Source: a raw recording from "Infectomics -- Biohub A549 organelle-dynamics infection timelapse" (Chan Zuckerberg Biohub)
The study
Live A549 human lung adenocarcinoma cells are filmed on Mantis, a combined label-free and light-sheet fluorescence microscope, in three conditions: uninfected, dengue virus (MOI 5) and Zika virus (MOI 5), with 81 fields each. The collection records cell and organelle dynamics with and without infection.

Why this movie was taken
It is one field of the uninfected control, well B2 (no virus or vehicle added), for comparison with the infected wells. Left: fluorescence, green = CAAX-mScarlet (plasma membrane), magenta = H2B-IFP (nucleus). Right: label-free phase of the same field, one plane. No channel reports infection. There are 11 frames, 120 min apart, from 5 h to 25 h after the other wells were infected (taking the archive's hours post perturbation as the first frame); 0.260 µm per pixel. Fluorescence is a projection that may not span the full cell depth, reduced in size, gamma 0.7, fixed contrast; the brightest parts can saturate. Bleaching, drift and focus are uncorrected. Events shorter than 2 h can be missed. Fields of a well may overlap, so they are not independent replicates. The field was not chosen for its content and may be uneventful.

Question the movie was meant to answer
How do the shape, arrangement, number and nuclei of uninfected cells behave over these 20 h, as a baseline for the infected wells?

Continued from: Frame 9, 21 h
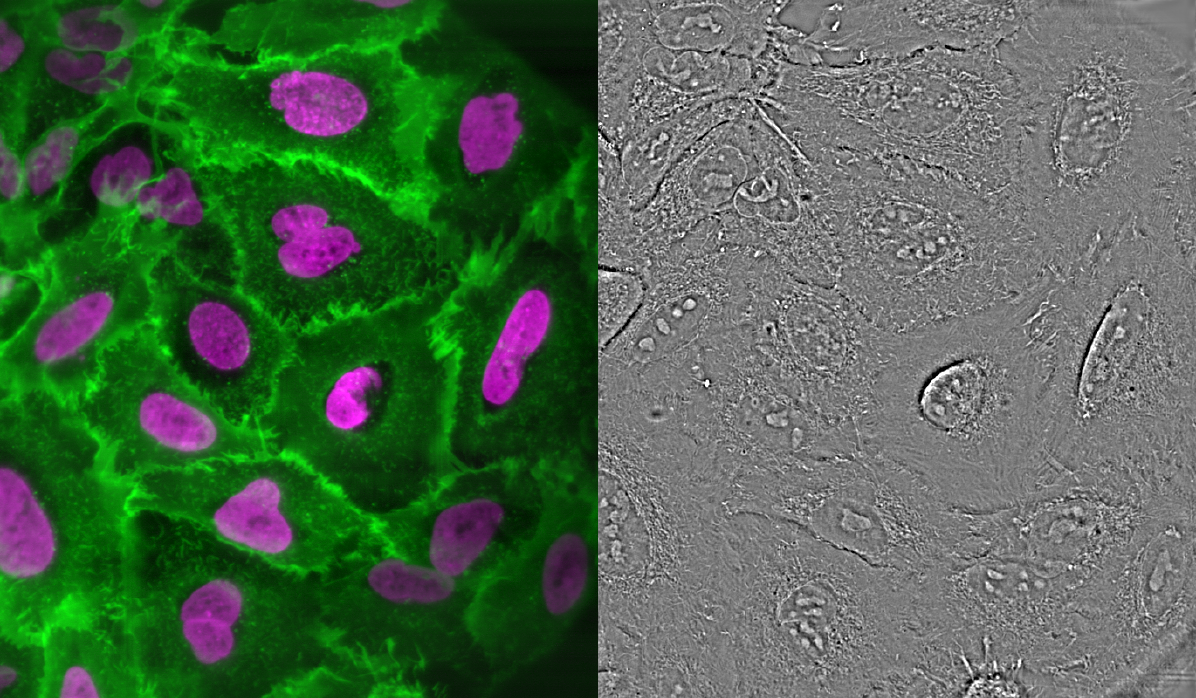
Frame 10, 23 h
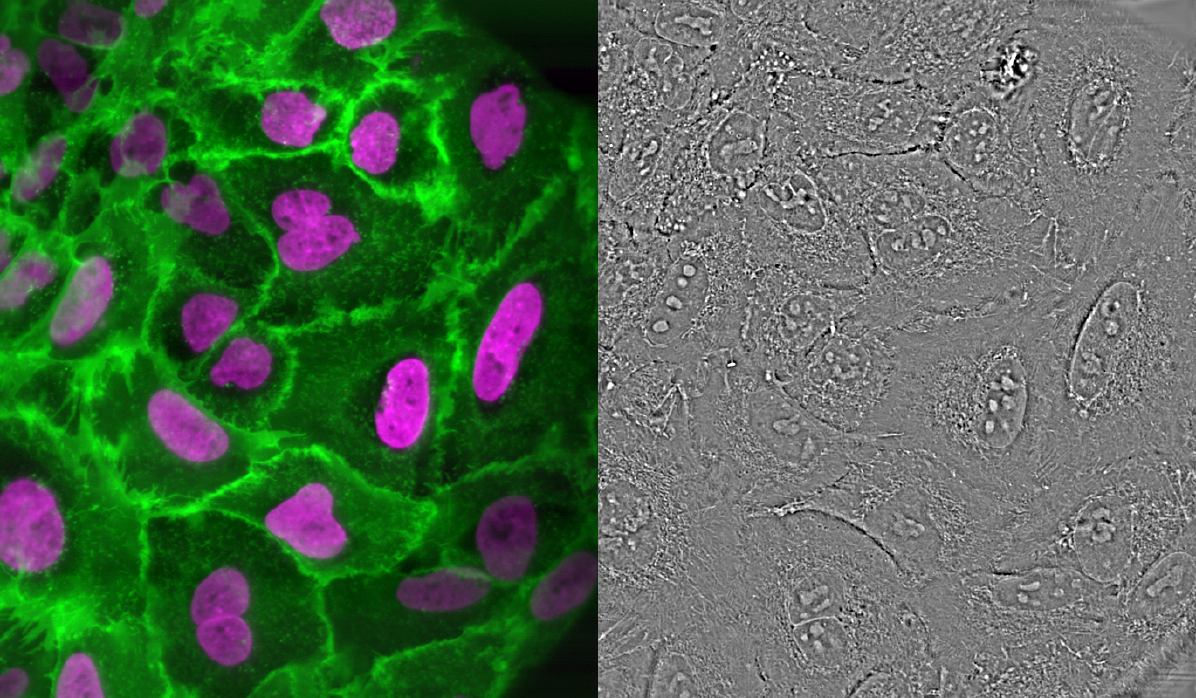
Proliferation continues: two more cells have probably divided since 21 h, again between frames. Left of centre, the grainy oval nucleus of about 240 µm² gives way to two of about 175 µm² each, with nucleoli in phase and a fine CAAX line between them. Near the top, the budded nucleus of about 365 µm² is replaced by two of roughly 200 µm² separated by CAAX borders. Both pairs fit sisters already flattened back in interphase, and the grainy chromatin of both parents at 21 h fits entry into mitosis, though a neighbour moving in could mimic the upper one. One left-of-centre daughter has a lobed rim, so irregularity may arise as a nucleus re-forms.

The bright central nucleus has filled out to a smooth oval, from about 185 to 308 µm², leaving only a shallow notch with CAAX puncta. This strongly supports reversible indentation and weakens the early-damage reading.

The edged body at left has been replaced by nuclear signal there, consistent with division; the spiked bottom body is gone, outcome unknown. The lower two-lobed nucleus keeps its waist, with a sharp H2B line between its lobes but no CAAX border, as where two nuclei overlap, so the cell may be binucleate. A refractile clump near the top holds only a faint H2B speck, probably a cell fragment or debris.

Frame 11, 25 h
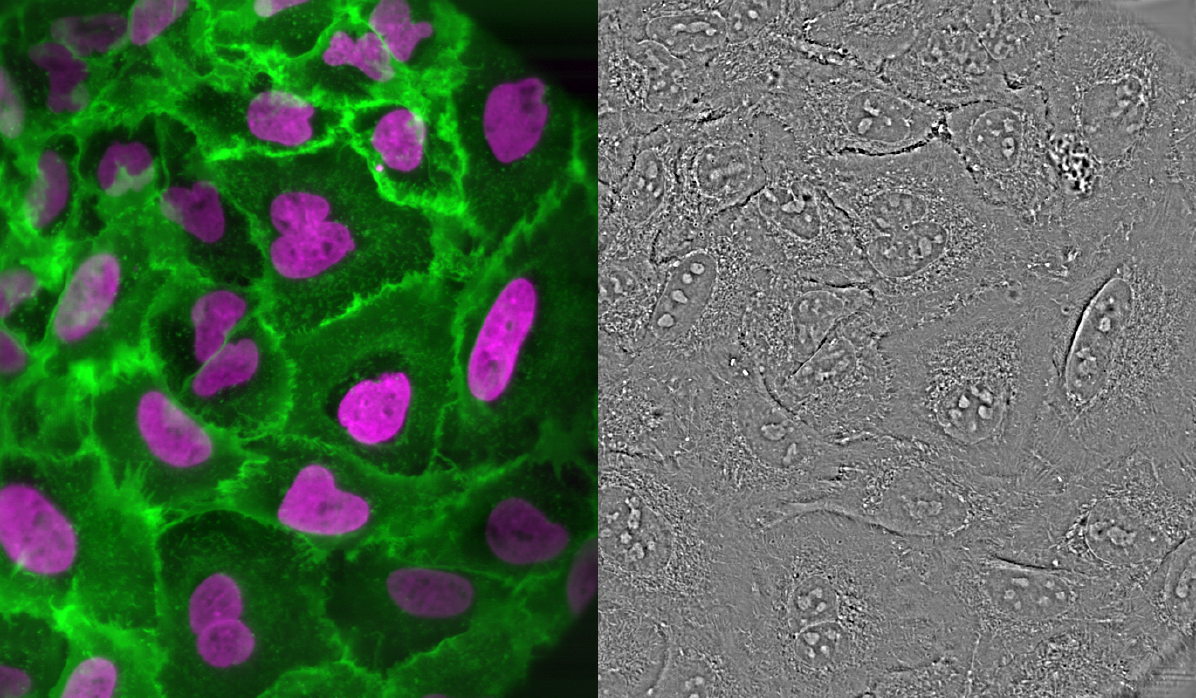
The sheet ends as a more continuous, still-moving layer, and no cell has condensed chromosomes. The left-of-centre sisters press together: their nuclei have elongated along a now sharper, straighter CAAX border with a matching phase line, supporting division into two cells. The lower sister's lobed rim has smoothed, so that irregularity was transient. At the top edge, a large, grainy nucleus is replaced by two smaller, ragged ones, probably another division between frames, though neighbours entering the field could mimic this.

The central nucleus has become a rounded wedge with clear nucleoli, again reshaped without dividing. A small H2B- and CAAX-positive spot now lies beside one presumed upper daughter; it may be a micronucleus or a fragment. The refractile clump has shifted across the cells, favouring debris.

The cleft nucleus and the lower two-lobed one persist. Without virus, then, the baseline includes gap closure, repeated probable divisions, and both reversible and lasting nuclear irregularity, without a clear cell death in view.

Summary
A549 cells stay attached while they crawl, exchange contacts and divide, so the sheet closes gaps by spreading and by adding cells. From 5 to 11 h the cells rearranged without a visible mitosis: CAAX-rich fronts covered the central gap by 9 h, a second gap opened on the other side of the central cell and was filled by a crawling neighbour by 13 h, and cells in the upper left contracted and reopened holes. At 13 h one upper cell rounded with condensed H2B in a plate. By 15 h two nuclei lay there in flattened cells. Further divisions, inferred from one nucleus giving way to two, followed at 17 h (two), 19 h, 23 h (two) and 25 h. Their presumed daughters respread, with smoother nuclei and visible nucleoli, within about 2 to 4 h.

Nuclei deformed throughout. A kidney-shaped nucleus rounded again by 13 h, and the central nucleus was deeply indented at 19 to 21 h and refilled by 23 h. The cleft nucleus stayed folded from 7 h to the end. By 25 h the layer was more continuous and crowded.

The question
The movie answers partly. Shape and arrangement are clear: cells stayed spread and mobile, gaps at 5 to 11 h were mostly closed by 15 h, and borders lay closer together at 25 h. Number rose from roughly 23 nuclei to about 31, counting those cut by the edge, so migration and drift contribute. Only the 13 h plate shows mitosis directly; the roughly six later divisions are inferred. Nuclei were often lobed, budded or indented, sometimes reversibly (19 to 23 h), and no clear death was seen. Such shapes alone therefore cannot mark infection. One field with 2 h gaps cannot give division, death or micronucleus rates for comparison.

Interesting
1. The central nucleus became a crescent around an H2B-poor hollow, which changed sides by 21 h and was gone by 23 h. Another field of this well shows a similar hollow at 17 to 19 h, round again by 21 h and followed by probable division by 23 h, so this is not unique. A centrosomal or Golgi-rich mass may press on a soft nucleus; vimentin is another candidate, since it gathers at nuclear concavities in breast cancer cells and is needed for TGFβ-induced nuclear dysmorphia in A549 (PMC11647624). Reversal is clear, cause uncertain. Film it every few minutes with Golgi, centrosome, vimentin and lamin markers, then depolymerise microtubules or deplete vimentin.

2. The cell with the budded nucleus apparently survived about 16 h, its chromatin turned grainy at 21 h and it probably divided by 23 h; a small H2B-positive spot lay beside one presumed daughter at 25 h. Nuclear defects may be carried through division. Confidence is moderate for its identity and low for a micronucleus. Track lineages in 3D with lamin, cGAS and centromere markers.

3. Every detected division here fell after 11 h, but this is probably local or chance: in another field of the same well a cell divided between 7 and 9 h, and in a third a cell was in mitosis at 11 h. A well-wide pause after plating is therefore unlikely, though a weaker delay remains possible. Test with a FUCCI cell-cycle reporter, faster imaging and several independent uninfected wells.

